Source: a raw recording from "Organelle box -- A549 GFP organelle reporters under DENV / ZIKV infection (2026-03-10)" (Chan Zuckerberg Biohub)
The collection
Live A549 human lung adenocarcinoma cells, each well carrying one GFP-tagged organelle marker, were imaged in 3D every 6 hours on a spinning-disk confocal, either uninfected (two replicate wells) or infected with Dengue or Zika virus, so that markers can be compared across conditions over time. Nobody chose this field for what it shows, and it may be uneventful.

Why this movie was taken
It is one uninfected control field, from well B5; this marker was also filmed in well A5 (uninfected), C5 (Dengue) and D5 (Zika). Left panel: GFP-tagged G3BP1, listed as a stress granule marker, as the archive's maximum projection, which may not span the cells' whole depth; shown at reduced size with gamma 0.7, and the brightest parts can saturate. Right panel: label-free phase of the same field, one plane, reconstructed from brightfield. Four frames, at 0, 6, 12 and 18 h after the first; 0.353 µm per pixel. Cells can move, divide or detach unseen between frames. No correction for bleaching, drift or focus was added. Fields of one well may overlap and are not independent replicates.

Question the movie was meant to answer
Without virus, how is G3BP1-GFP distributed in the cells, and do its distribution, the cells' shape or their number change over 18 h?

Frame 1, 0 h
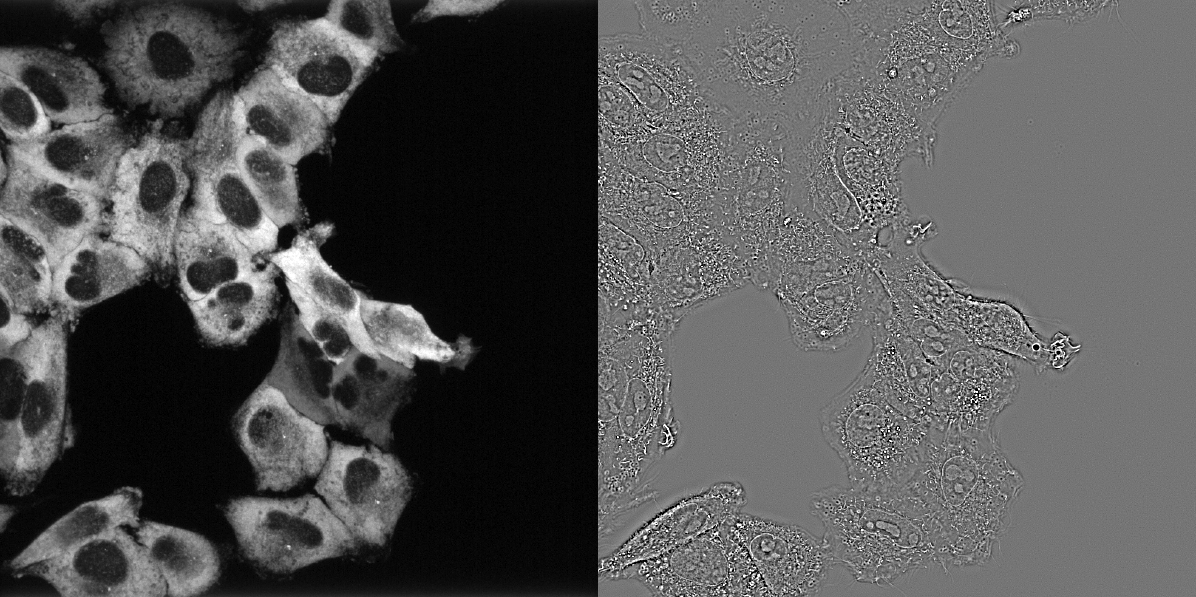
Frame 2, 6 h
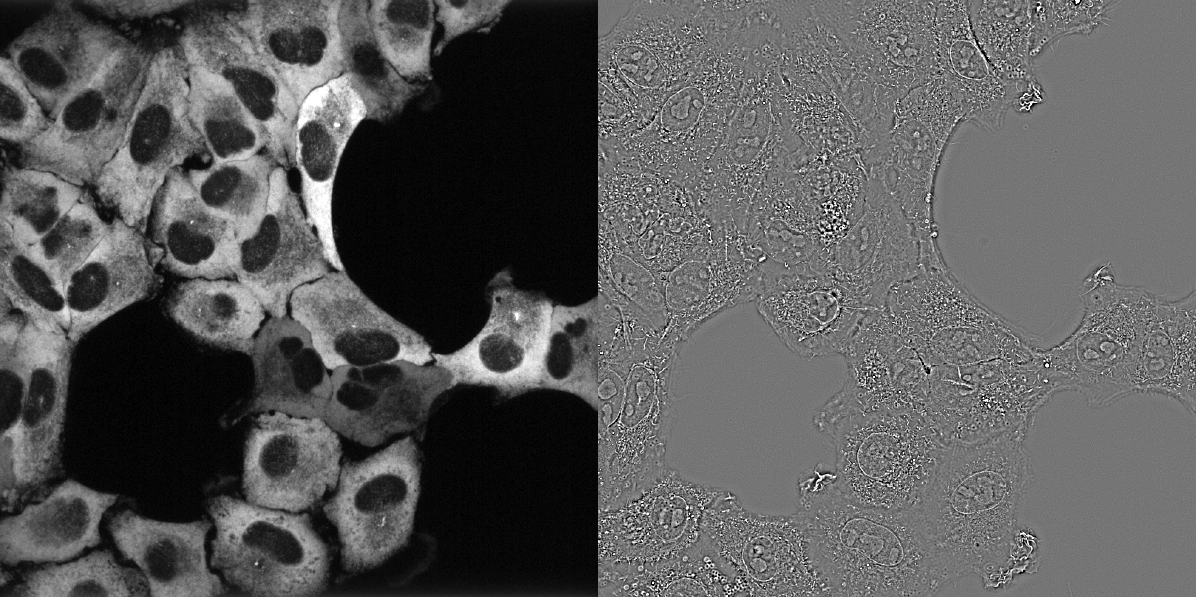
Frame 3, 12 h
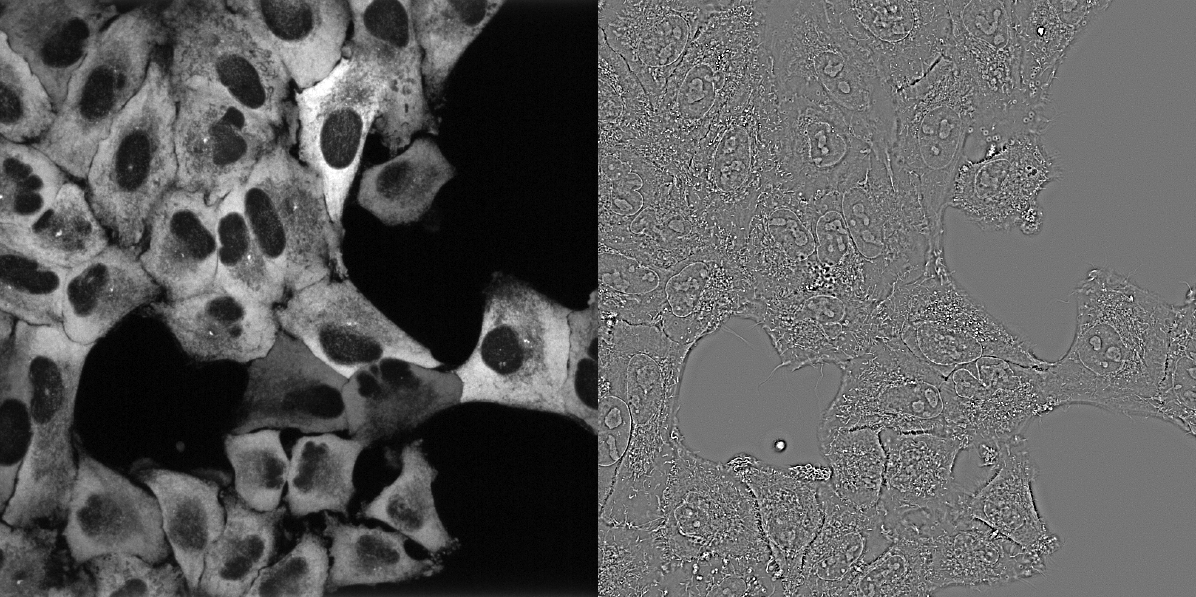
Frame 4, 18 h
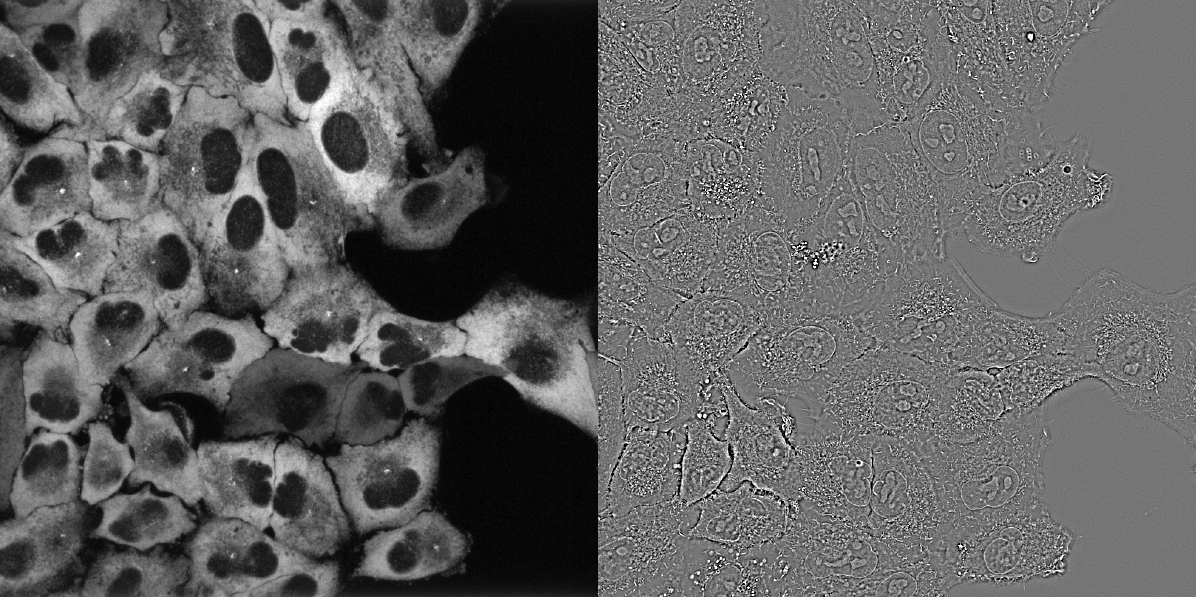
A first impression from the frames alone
Three neighbours pack their nuclei together and point their punctum zones outward. Seen: at 18 h three nuclei lie close together near shared borders. In each cell the dim, mottled zone with its punctum lies on the side away from the other two nuclei: left, below and right of the cluster. At 12 h the arrangement is weaker and its membership may differ. Known: in many adherent cells contacts shift the nucleus toward the junction and the centrosome and Golgi away from it. Inference: the puncta may mark a shared nucleus-centrosome polarity set by contacts, giving a small rosette inside a non-polarised cancer sheet. Chance, or a multinucleate cell with weak borders, is possible with only three nuclei.

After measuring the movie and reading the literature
Clustered nuclei with bright dots facing outward
Three neighbouring uninfected lung cancer cells have bunched nuclei with a bright G3BP1 dot roughly on the outer side of each, but 49 of 89 hand-marked cells in four fields also carry the dot well away from the nearest nucleus, so the trio is no more than that common tendency would produce by chance.

The cause cannot be tested here: no centrosome, Golgi or junction marker was imaged, and marking was not blind.

At 18 h three adjoining A549 cells have nuclei 17-24 µm apart, each with a bright G3BP1-GFP dot in a dim, mottled zone. Two of three dots point clearly outward (7° and 25°); the third is 64° off. At 12 h a similar row exists with one cell apparently exchanged, so it is not a stable cluster. Separate dots and visible borders make one multinucleate cell unlikely, though one border is faint.

Is the trio special? No excess was found. In six frames from four uninfected fields in two wells, 49 of 89 hand-marked dots point away from the nearest nucleus, 12 toward and 28 between; mean cosine -0.38, or -0.37 without the trios. The other three fields have the same sign (-0.21, -0.42, -0.54), the first not significant alone. Given this bias, a trio scoring as low as the 18 h one arises with p=0.12, and the best of the 16 compact triples would do so in 68% of draws, or 39% with purely random directions.

What makes the tendency? In 64 whole cells the dot points toward the cell's centre (mean cosine +0.56), which itself lies away from the neighbour (-0.47). Mirroring dots about that axis leaves -0.36 of -0.44 (p=0.17). Off-centre nuclei therefore account for most of it. Against this, in the 50 clearly off-centre cells the figures are -0.39 and -0.53 (p=0.07), cells with neutral off-centring still show -0.34 (n=17), and random cytoplasm at the same radius gives only -0.08. A small neighbour effect remains possible. Of 12 mutual-nearest pairs, 5 have both dots pointing away and 3 have one pointing toward; sisterhood is unknown.

The size of the bias is uncertain. An automatic picker gave only -0.15 against -0.02 expected (n=87, p=0.045), agreeing with 50 of 87 hand picks, and high-contrast dots alone give -0.27 (n=39). The maximum projection can distort single directions or hide borders, and cells without a clear dot were omitted. A Dengue field was only viewed; by 18 h it holds many extra G3BP1 spots.

That the dot marks the centrosome region is inferred from its juxtanuclear position. The record has no paper. The nearest paper opened, the review PMC10604632, covers centrosome position and adhesion and cites work on cadherins and nucleus-centrosome position that I could not open. What remains new is a modest measurement in four fields, to be tested with pericentrin, GM130 and E-cadherin staining and blind marking.

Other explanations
These are not exclusive.
(1) Contacts actively set nucleus-dot polarity: about 30% as a contributor to the general bias, about 5% as a special rosette. For: stronger for near than far neighbours (-0.50, n=44; -0.27, n=45), and the p=0.07 mirror result. Against: whole-set mirror test p=0.17; trio membership changes; no contact marker. Untested causally.
(2) Sister cells with mirror symmetry: about 15% for some pairs, below 5% for the three. In 5 of 12 mutual-nearest pairs both dots point away (cos<-0.5); in 3 of 12 one dot points toward the neighbour. No division or lineage was seen.
(3) One multinucleate cell: about 5%. Against: three separate dots and zones, borders between nuclei. The lower border at 18 h is faint and no membrane stain exists.
(4) Picking bias produces most of the population bias: about 20%. For: automatic result only -0.15, 50 of 87 agreement, -0.27 for high-contrast dots, unblinded marking. Against: the automatic bias has the same sign and exceeds its own null (p=0.045).
(5) A granule unrelated to the centrosome: cannot be tested.

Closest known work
PMC10604632 (opened, passages only) is the nearest paper opened: a review of microtubules, polarity and adhesion. Same: places the centrosome/MTOC off-centre in cells with junctions. Differs: it describes a position toward apical or intercellular junctions, not away from neighbours, and the passages read contain no G3BP1 dot or A549 vector measurement. Its reference list names Dupin, Camand and Etienne-Manneville 2009, 'Classical cadherins control nucleus and centrosome position and cell polarity'; I could not open that paper (a check was a guessed id), and my memory that contacts shift nuclei toward and centrosomes away from them is only a lead. Abstracts only: PMC7290758 (Golgi-centrosome association over the cell cycle), PMC6373915 (nucleus-Golgi position in motile fibroblasts), PMC4350100 (nuclear lobulation and microtubules). The search on G3BP1 and the centrosome gave nothing on this. Left as new: only a modest statistical description of G3BP1-dot direction in four A549 fields.

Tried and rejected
Seedless segmentation and spot finding failed (gaps taken for nuclei or dots), so nuclei and dots were hand-marked, snapped to local maxima and displayed. Free-edge orientation was weak (mean cos +0.14, n=53). A special outward triad was not above chance. A stable cluster was rejected: membership changes.
Projection and excerpting: the maximum projection can overlay dots and nuclei at different depths, shorten vectors and blur overlapping borders; it could distort a single cell's direction but has no evident way to create a field-wide bias relative to neighbours. It could hide a faint border, so it bears on rival 3. The trio was picked by eye from one of four frames, and that selection can produce its score (39% to 68%). Cells without a clear dot were left out, which may bias the sample. Gamma, drift and bleaching do not alter directions within a frame. Fields and frames are not independent, so p values are optimistic.

